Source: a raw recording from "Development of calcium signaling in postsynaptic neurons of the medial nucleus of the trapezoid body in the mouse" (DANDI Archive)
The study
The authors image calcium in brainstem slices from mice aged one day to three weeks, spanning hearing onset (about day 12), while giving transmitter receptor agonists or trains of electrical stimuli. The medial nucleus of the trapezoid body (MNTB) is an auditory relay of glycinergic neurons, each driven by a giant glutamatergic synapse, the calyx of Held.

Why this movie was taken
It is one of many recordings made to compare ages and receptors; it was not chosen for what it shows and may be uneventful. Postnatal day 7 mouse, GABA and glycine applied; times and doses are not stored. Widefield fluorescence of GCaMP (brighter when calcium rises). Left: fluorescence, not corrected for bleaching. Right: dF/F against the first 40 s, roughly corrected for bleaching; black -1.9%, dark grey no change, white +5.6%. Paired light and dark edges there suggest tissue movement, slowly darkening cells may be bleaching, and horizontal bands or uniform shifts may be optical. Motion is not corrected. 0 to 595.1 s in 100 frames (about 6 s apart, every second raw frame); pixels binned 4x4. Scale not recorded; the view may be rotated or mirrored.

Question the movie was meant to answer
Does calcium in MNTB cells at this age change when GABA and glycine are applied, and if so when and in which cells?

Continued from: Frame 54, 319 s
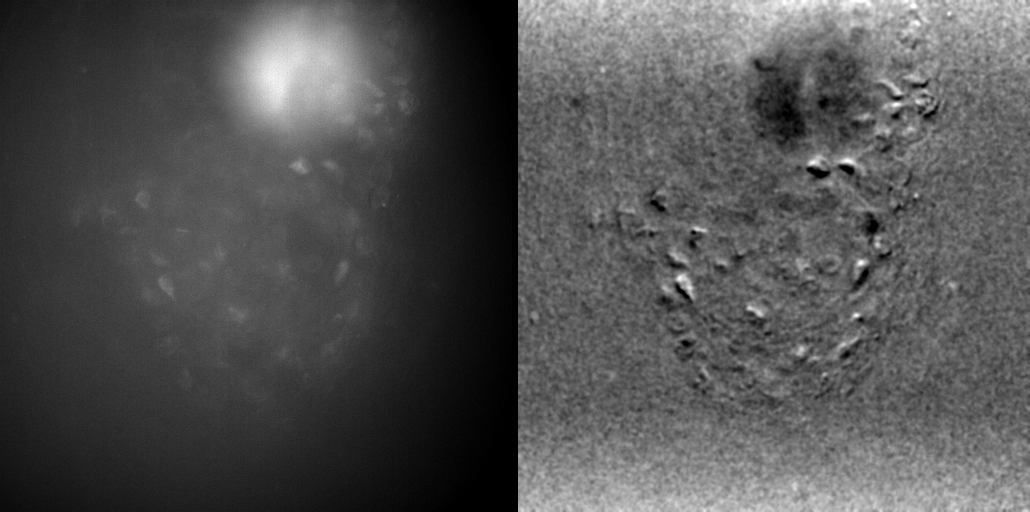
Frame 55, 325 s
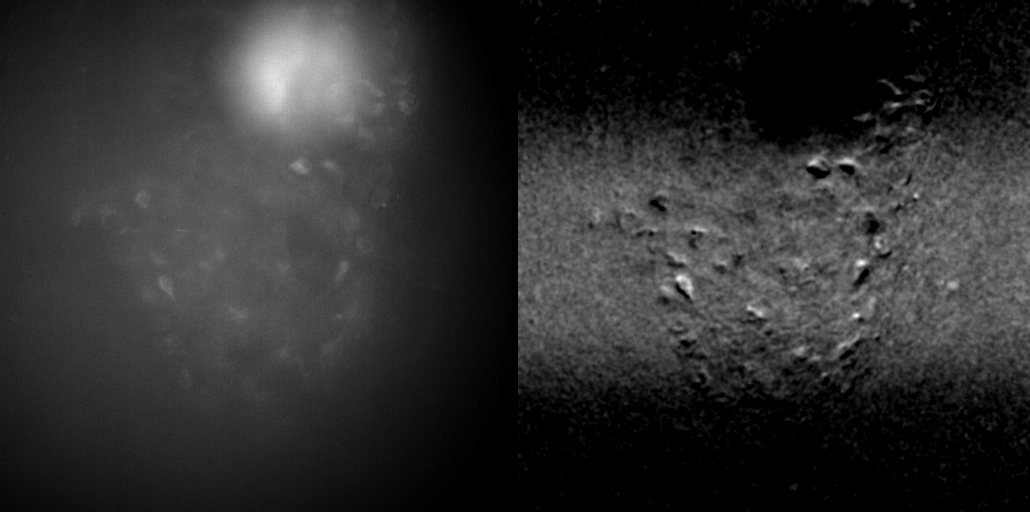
The MNTB neurons show no new calcium response between 319 and 325 s. The elongated soma on the side away from the patch stays light inside with the same sharp dark edge, the ring-shaped soma above it stays mostly dark, and the two bright cells below the patch keep their paired edges. On the side facing the patch, the rearranged edges seen at 319 s also largely persist, so the slice is probably holding its latest position or focus. A sustained calcium rise in the elongated soma remains possible, but nothing in this interval strengthens it.

The tissue above and below the group drops well below baseline within 6 s, taking neurons, cell-free tissue and the patch with it. This is optical, and it could mask small responses in the outermost cells. It is not evidence of a calcium fall or of inhibition by GABA or glycine, whose arrival remains unproven.

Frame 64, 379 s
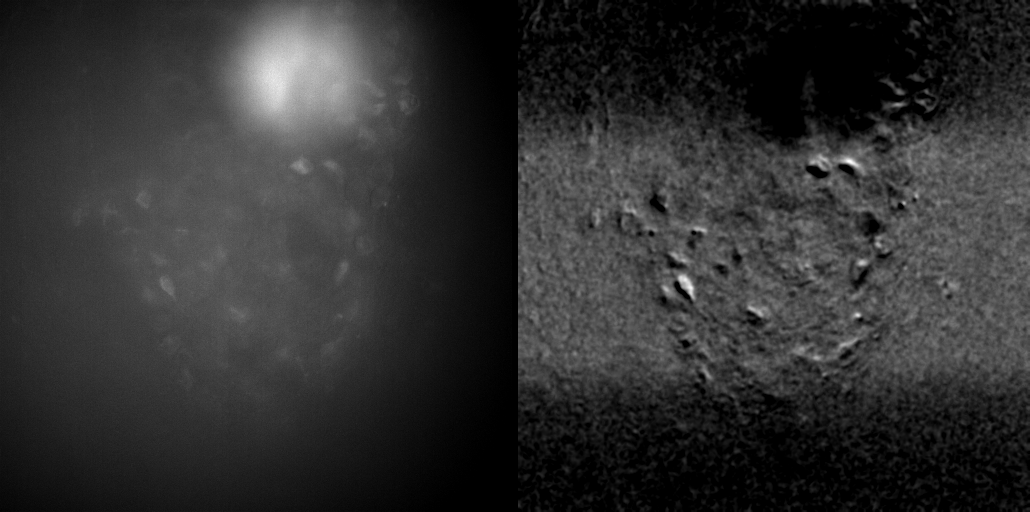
The MNTB neurons still show no shared calcium rise; instead, individual somata drift apart in brightness over tens of seconds. The elongated soma facing the patch loses most of its light body by 343 s and is largely dark with a thin light margin at 379 s. A small soma between the centre and the far side turns from light to dark, and the soma near the middle gains a dark lower edge. Those reversals weaken the sustained calcium entry I left open at 307 s for the middle cell, and slow drift or refocusing fits better.

The elongated soma away from the patch is the exception, looking slightly brighter inside by 379 s. Yet it has been lighter since 96 s and keeps its dark edge, so a response starting now is unlikely.

The cell at the edge of the patch keeps cycling behind the optical darkness: in the plain fluorescence it dips slightly near 340 s, recovers, and falls to about half its usual brightness above the surroundings at 367 to 379 s.

The darkness above and below the group deepens around 349 s and partly lifts at 379 s, across cells and cell-free tissue alike, so it is optical. It reveals neither agonist arrival nor inhibition.

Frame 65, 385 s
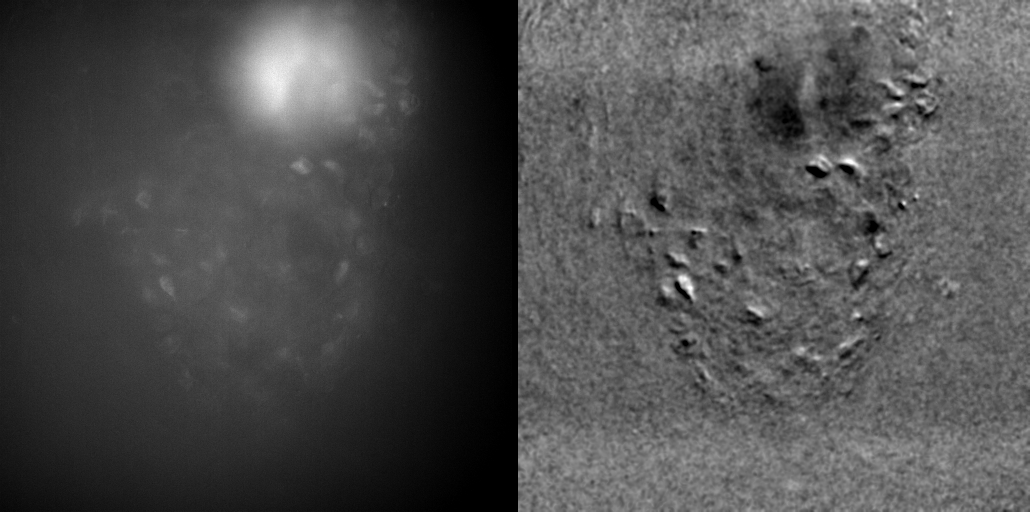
The MNTB neurons show no new calcium response between 379 and 385 s. The elongated soma on the side away from the patch is as light inside as before and keeps its sharp dark edge. The small soma between it and the centre stays dark, and the cell near the middle and the two bright cells below the patch keep their paired edges. This steadiness over 6 s fits a lasting displacement or refocusing, although a calcium plateau in the elongated cell is not excluded. The cell at the edge of the patch is still in its low state.

The tissue above and below the group returns abruptly to about baseline, across neurons and cell-free areas alike, and much of the patch's darkness lifts with it, so this is optical. With the darkness gone, the somata beside the patch show paired edges and the lowest cells of the group show no distinct rise, so no large, lasting response remains there. GABA or glycine action remains unproven.

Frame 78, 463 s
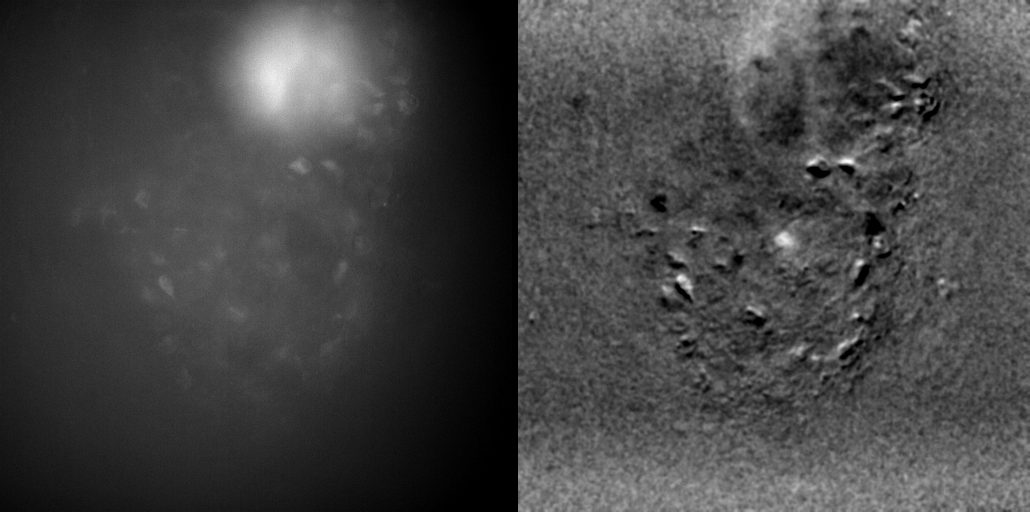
One cell near the centre of the MNTB group switches on. A compact, roughly soma-sized signal is absent at 391 s, stands about 2.5% above its previous level at 397 s, then climbs slowly to nearly 4% by 463 s. It lies where the faint rise of the first minute was. It has no dark partner, it shows in the plain fluorescence, and the paired edges on the two bright cells below the patch barely change, so a shift is a poor explanation. Its blurred outline suggests a cell slightly below focus.

A rise within 6 s followed by a plateau of more than a minute fits a cell that depolarizes abruptly and stays so, or one that releases calcium from internal stores. GABA-A or glycine receptors in a neuron with high internal chloride could be the trigger, but bath agonist should reach many cells, and no others switch on with it. The cell at the edge of the patch recovers at 391 s and dips again from 445 s, on its own schedule. Slow spontaneous calcium events lasting up to about 200 s occur in both neurons and astrocytes of striatal slices (PMC3893197), so cell type and cause stay open.

The patch gains a light rim while its interior stays mottled, probably from drift. The changes above and below the group remain optical.

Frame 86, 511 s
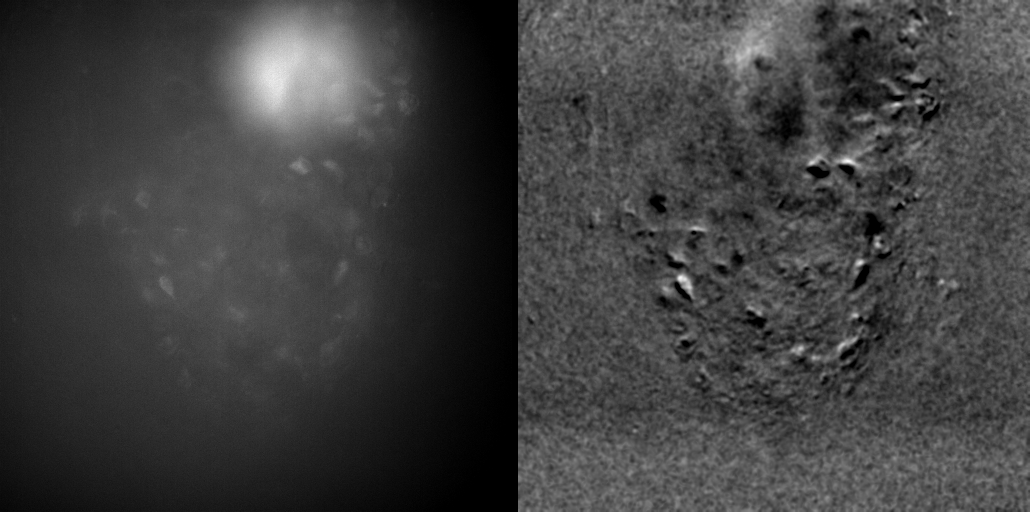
The cell-sized signal near the centre of the MNTB group ends abruptly. It reaches about 4% above its earlier level at 481 s, loses roughly two thirds of that by 487 s, is nearly gone by 493 s, and a faint tail merges into the surroundings by about 505 s, with no return by 511 s. The paired edges on neighbouring somata, including the two bright cells below the patch, barely change, so a shift or refocusing of the whole slice is unlikely.

If this was calcium, a plateau of about 85 s with a fast start ended within seconds, as would happen if depolarization stopped, voltage-gated channels closed and pumps cleared the cytoplasm; the end of release from internal stores would look similar. Full recovery argues against calcium overload in a failing cell. A glial transient, or blurred debris leaving the light path, remains possible.

No other neuron falls with it. The cell at the edge of the patch is largely back in its bright state from 469 s. A shared depolarization by GABA or glycine is not supported. The fading light bands above and below the group are optical.

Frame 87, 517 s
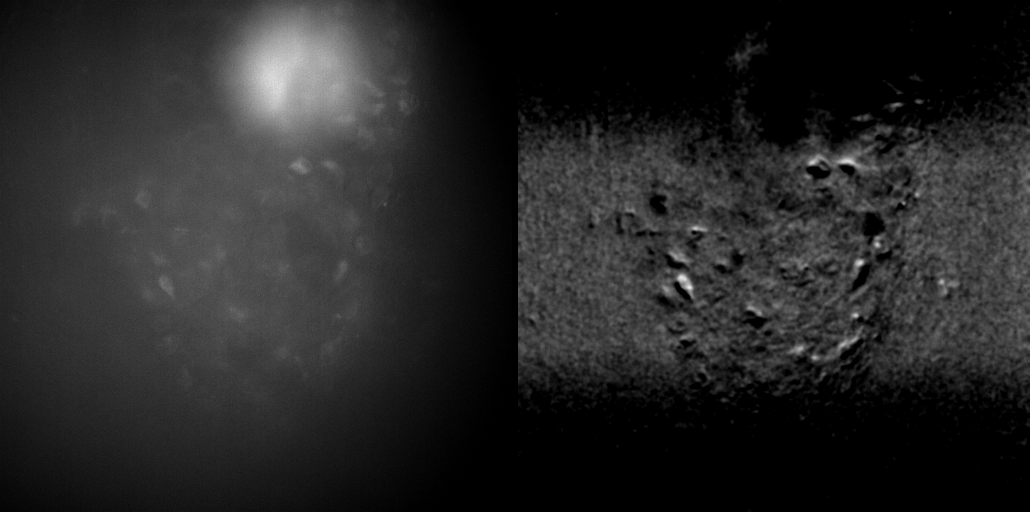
The MNTB neurons show no new calcium response between 511 and 517 s. In the middle of the group, where cells can still be read, the elongated soma on the side away from the patch keeps its light body and sharp dark edge, and the two bright cells below the patch keep their paired edges. The central cell-sized signal does not return.

The tissue above and below the group falls to the bottom of the dF/F range within 6 s, across neurons, cell-free tissue and the patch alike, so this is optical. It hides the patch and the lowest cells in dF/F, where a small response could now be missed, although the plain fluorescence still shows the cell at the patch's edge in its bright state. One soma on the side facing the patch looks darker and rounder, but the centre also dims slightly, so a calcium fall or inhibition by GABA or glycine cannot be inferred.

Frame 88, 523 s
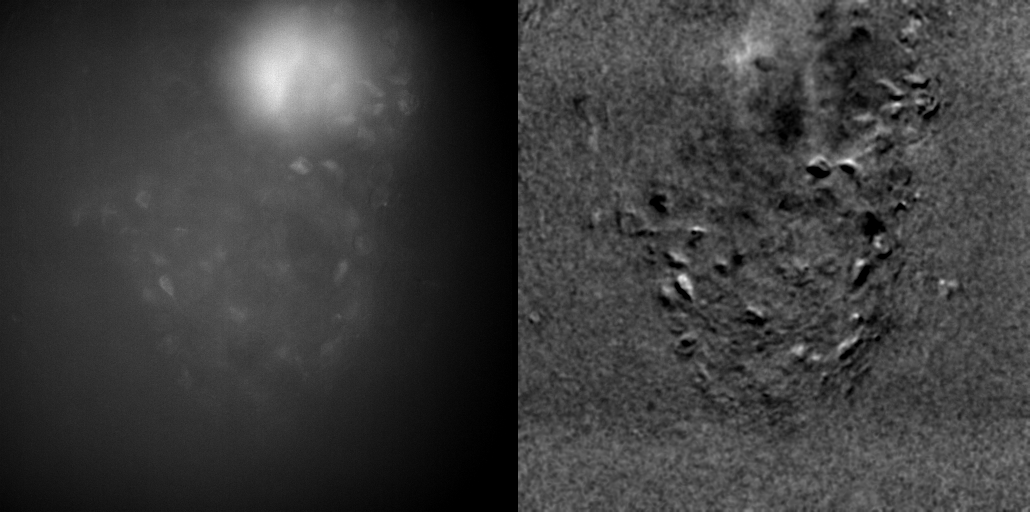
The MNTB neurons show no new calcium response between 517 and 523 s. The elongated soma on the side away from the patch keeps its light body and dark edge, and the two bright cells below the patch keep their paired edges. The soma that looked darker and rounder on the side facing the patch stays dark but becomes slightly less compact, which fits local drift or refocusing better than a progressive calcium fall.

The tissue above and below the group returns to about baseline within 6 s, across neurons and cell-free areas alike, so this is optical. It uncovers the lowest cells, where no distinct new rise appears. Two light spots nearby have little dark pairing, but they were already present at 517 s; a small calcium plateau there is possible but unproven. The patch regains its mottled pattern, probably from drift. Neither depolarization nor inhibition by GABA or glycine can be inferred.

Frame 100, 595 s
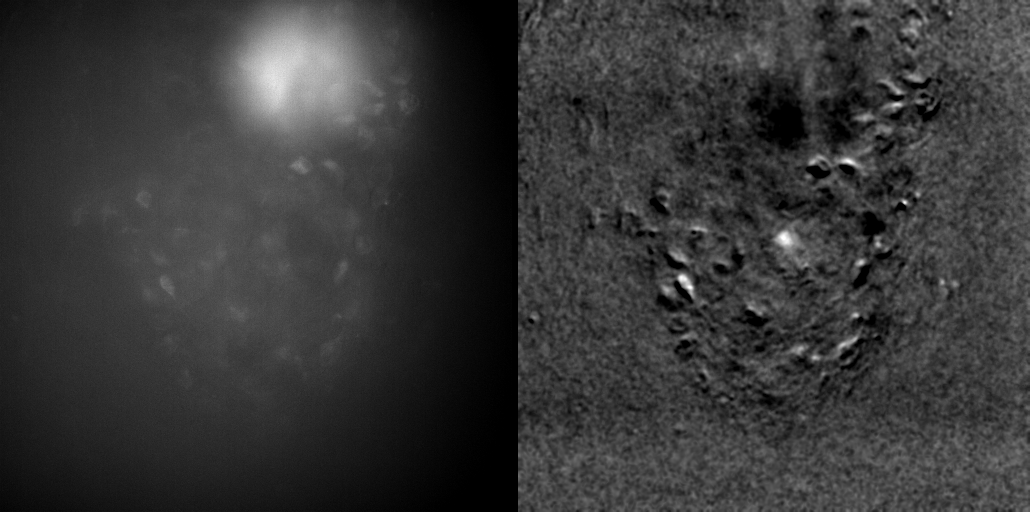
The cell-sized calcium signal returns at the same place near the centre of the MNTB group. It is absent at 577 s, already about 3.7% above its previous level at 583 s, and climbs to about 4.4% at 595 s, repeating the fast start and slow climb of the first large event. It has no dark partner, and the paired edges on the two bright cells below the patch stay nearly constant, so a whole-slice shift is unlikely.

Recurrence in place weakens the passing-debris explanation I offered at 511 s. It fits repeated calcium entry or release in one neuron or glial cell, probably slightly out of focus; in striatal slices both cell types produce slow spontaneous transients lasting from seconds to minutes (PMC3893197).

No other soma switches on with it. Around 553 to 571 s several somata gain contrast while others beside them lose it, and most of these changes reverse by 595 s; mixed directions and a change in overall sharpness point to refocusing. The cell at the edge of the patch stays bright throughout, and the ring-shaped soma nearest the patch is still slightly raised. The recording ends without evidence of a shared response to GABA and glycine. Without application times, these cells' signals cannot be tied to either agonist, nor can silence elsewhere be called inhibition.

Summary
MNTB principal neurons are driven by the calyx of Held. Their GABA-A and glycine receptors pass chloride, so these transmitters can depolarize a cell and open calcium channels while internal chloride is high, or inhibit it once KCC2 has lowered chloride. Day 7 probably lies near that switch.

The neurons showed no shared calcium rise in 595 s. The slice drifted steadily by about a tenth of a soma's width, with sideways excursions at 60 and 301 s, and this explains the paired light and dark edges on most somata, including the elongated soma away from the blurred patch. Abrupt changes above and below the group were optical.

Three cells changed in steps that movement does not explain. A cell at the edge of the patch lost its brightness abruptly and regained it several times (30-48, 96, 144-168, 246-270, 301, 367-385 and 445-463 s are the clearest falls). A ring-shaped soma facing the patch brightened within 6 s at 144 s and then declined slowly, never fully returning. A cell near the centre switched on at 397 s, climbed to about 4% by 481 s, was nearly gone by 493 s, and switched on again at 583 s.

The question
The movie answers only partly. It shows no common calcium rise: followed with the moving tissue, the visible somata share only a slow loss of contrast, as bleaching would give. Calcium probably did change in three single cells, at different times and in different directions. The earliest of these changes, in the cell at the patch's edge, fell within the first 40 s and then kept recurring, which looks spontaneous. The 144 s and 397 s onsets could be drug responses of single cells, but without application times they cannot be tied to GABA or glycine, and bath agonist should reach many cells. In two recordings from day 1 and day 2 under the same label, brightness rose across the field by roughly a tenth; the cause of that is not proven, but nothing similar happens here. A large, lasting, shared calcium rise is therefore unlikely at this sampling, while brief or small responses could be missed. The absence of a rise does not show inhibition, because hyperpolarization, shunting, subthreshold depolarization and failed delivery could all look alike.

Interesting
1. The central cell repeats one pattern: onset within 6 s, a slow climb, an end within seconds to tens of seconds, then the same onset again. A plateau depolarization in a neuron or store release in a neuron or astrocyte could do this; slow spontaneous events up to about 200 s long occur in both cell types in striatal slices (PMC3893197). I am fairly confident that it is calcium and unsure of the cell type. Tests: agonist-free recordings, tetrodotoxin, calcium-channel block, store depletion, a glial marker and focal stacks.

2. The same cell was probably weakly active in the first minute. A cell-sized area at its position rose by about 0.4% by 12 s and dropped by about 0.6% at 72 s, against a darker spot at 0 s. Confidence is moderate, since the step is small. Test: extract this trace from all raw frames after motion correction.

3. The cell at the patch's edge spends most of its time bright and falls for about 6 to 30 s at irregular intervals, with no lasting fall after about 470 s. It may be a tonically active cell that pauses, perhaps one damaged or depolarized near the patch. Something passing over it is less likely, because it returns to a similar level in the same place. Test: record from it electrically, or block spikes and see whether the bright state ends.

4. One soma next to the ring-shaped cell darkens gradually from about 150 s. Falling calcium, bleaching or drift could explain it; I favour the last two. Test: a calcium-insensitive reference dye with focus tracking, and gramicidin perforated-patch recording for chloride direction.

